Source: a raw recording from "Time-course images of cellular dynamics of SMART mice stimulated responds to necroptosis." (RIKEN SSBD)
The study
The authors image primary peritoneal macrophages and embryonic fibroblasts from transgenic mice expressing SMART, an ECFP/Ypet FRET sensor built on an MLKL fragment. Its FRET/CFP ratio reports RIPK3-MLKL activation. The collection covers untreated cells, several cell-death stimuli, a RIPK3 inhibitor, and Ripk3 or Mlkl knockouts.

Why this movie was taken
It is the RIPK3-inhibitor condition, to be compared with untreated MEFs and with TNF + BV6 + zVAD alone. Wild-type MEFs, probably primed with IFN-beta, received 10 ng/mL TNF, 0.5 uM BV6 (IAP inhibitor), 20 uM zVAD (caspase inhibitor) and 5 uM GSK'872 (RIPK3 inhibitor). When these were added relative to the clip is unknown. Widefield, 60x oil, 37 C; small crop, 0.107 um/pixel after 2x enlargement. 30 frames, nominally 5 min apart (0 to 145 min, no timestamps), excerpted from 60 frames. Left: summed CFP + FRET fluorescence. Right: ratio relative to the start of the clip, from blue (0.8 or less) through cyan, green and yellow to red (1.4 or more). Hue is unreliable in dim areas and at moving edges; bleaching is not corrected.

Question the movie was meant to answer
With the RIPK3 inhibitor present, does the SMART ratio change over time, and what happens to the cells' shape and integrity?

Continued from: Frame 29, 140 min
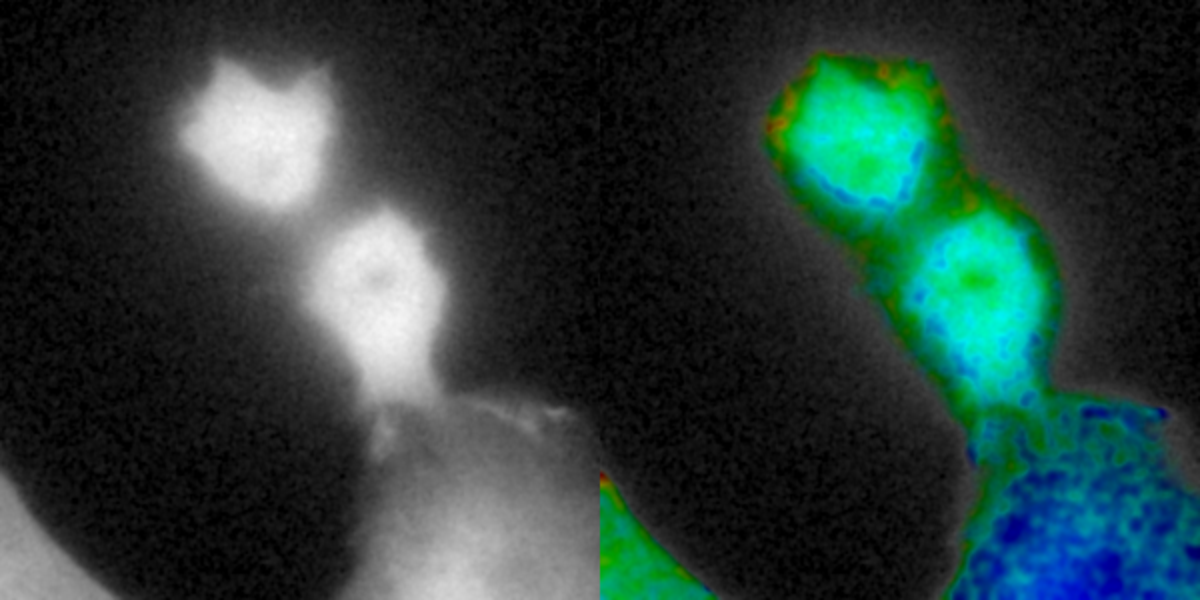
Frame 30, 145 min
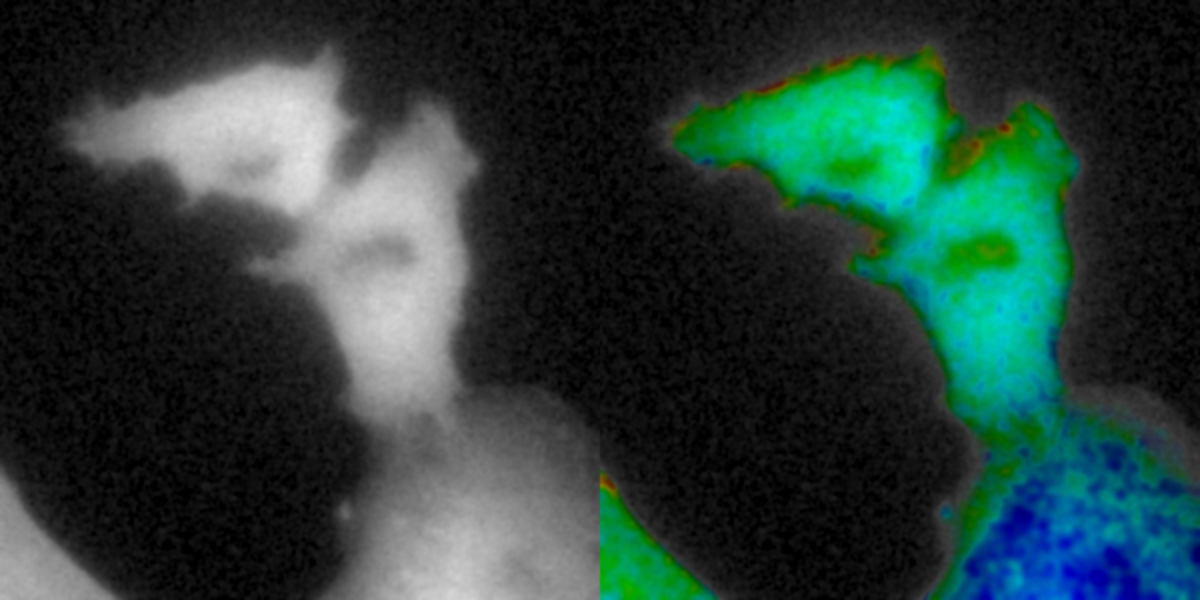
Both daughters are re-spreading and probably rebuilding their nuclei, so the fibroblast appears to have completed division rather than died. The far daughter stretches a long, pointed protrusion away from its sibling, while the near one sends a broad protrusion alongside it and a small spiky one from the opposite flank, probably through renewed actin assembly and adhesion. The sisters now meet at a narrow junction, which could be a midbody bridge or new contact, so abscission remains unresolved.

A sensor-poor, elongated zone now lies in each daughter. The near one has grown from the small spot at 140 min, favouring a re-forming nucleus over a vesicle; SMART exclusion suggests restored nuclear compartmentation.

SMART dims as the cells flatten but stays inside them, with roughly 95% of the summed signal the parent had at 100 min. At equal brightness the daughters read about 0.04 above the parent at 100 min, which only returns them to the level at 0 min. The neighbour shows no such lasting rise and stays intact, spreading a faint veil. Over 145 minutes no cell shows the large rise, about 0.2, or the sensor loss of the dying fibroblast in the companion movie without GSK'872. That supports RIPK3 inhibition, with few cells and an unknown dosing time as the main limits.

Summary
SMART carries an MLKL fragment between ECFP and Ypet, so its FRET/CFP ratio reports RIPK3-MLKL activation. From other work, TNF with IAPs and caspases inhibited lets RIPK1 engage RIPK3, which phosphorylates MLKL so that it permeabilises the plasma membrane. GSK'872 blocks RIPK3's kinase activity and abolished the rise of SMART's parent sensor in L929 cells given TNF and zVAD (PMC6203740). From 0 to 100 min the central fibroblast stayed spread and motile: its lamella ruffled and advanced, the corner beside the nucleus put out short-lived protrusions (25, 45 and 75 to 80 min), and its tail kept contact with a neighbour. From 105 min it retracted, losing its visible nuclear exclusion zone by 115 min and becoming a compact oval by 130 min. By 135 min it had become two similar bodies, which re-spread at 140 min and showed nucleus-like, sensor-poor zones by 145 min. This sequence is best explained by mitosis and cytokinesis, though chromosomes were unlabelled. The neighbour ruffled throughout. All the cells in view kept their sensor, and none showed a large rise in ratio.

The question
Largely answered for these few cells. At equal brightness the central cell's ratio drifts down by about 0.04 from 0 to 100 min, rises by about 0.04 during rounding (mostly by 115 min) and then holds, ending near its starting value. In the companion movie with TNF, BV6 and zVAD alone, a fibroblast also retracts and rounds, but its ratio rises by about 0.2 within 20 min and its signal then falls steeply, although it partly leaves focus and view. Untreated fibroblasts stay flat over 45 min. The central cell here changes shape dramatically too, but its re-spreading at 140 to 145 min shows that it divided rather than died, and the neighbour stays intact. Retraction alone would therefore mislead; the ratio and the outcome separate the two conditions. This supports RIPK3 inhibition. Dosing time is unknown and few cells are seen, so how completely or for how long GSK'872 protects is not shown.

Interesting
1. The fibroblast apparently divides despite TNF, BV6 and zVAD, so blocking RIPK3 may preserve proliferation as well as survival. Division is likely; preserved proliferation is a guess from one cell. The division may not be faithful: a SMAC mimetic combined with zVAD caused chromosome alignment defects in other cells, rescued by RIPK1 kinase inhibitors (PMC6375735). Test: label chromatin, count divisions and lagging chromosomes with GSK'872, with a RIPK1 inhibitor and in untreated cells, and follow the daughters for later death.

2. SMART's ratio rises by about 0.04 as the cell rounds, and the daughters stay that far above the parent at 100 min at equal brightness. Because the rise persists after re-spreading, saturation and thickness are unlikely to be the whole cause, and bleaching should not reverse the earlier decline. RIPK3 associates with RIPK1, FADD and caspase-8 in mitotic MEFs (PMC6375735), so weak sensor engagement in mitosis is possible; mixing of nuclear with cytoplasmic sensor or mitotic phosphorylation are alternatives. Confidence is low, from one cell. Test: image mitoses in untreated, Ripk3-knockout and phosphosite-mutant-sensor cells; the mutant still reports necroptosis (PMC6203740), so losing only the mitotic rise would point to mitotic phosphorylation.

3. The neighbour keeps a lower ratio than the central cell from beginning to end, even at equal brightness. The third cell reads higher, but at equal brightness the gap is small at the start and end, so that difference is less secure. The cause is unknown: sensor processing, expression level, endogenous MLKL or uneven background could each contribute. Test: measure background-corrected ratios against sensor level in many untreated wild-type and Mlkl-knockout cells, then ask whether baseline predicts time to death without GSK'872.

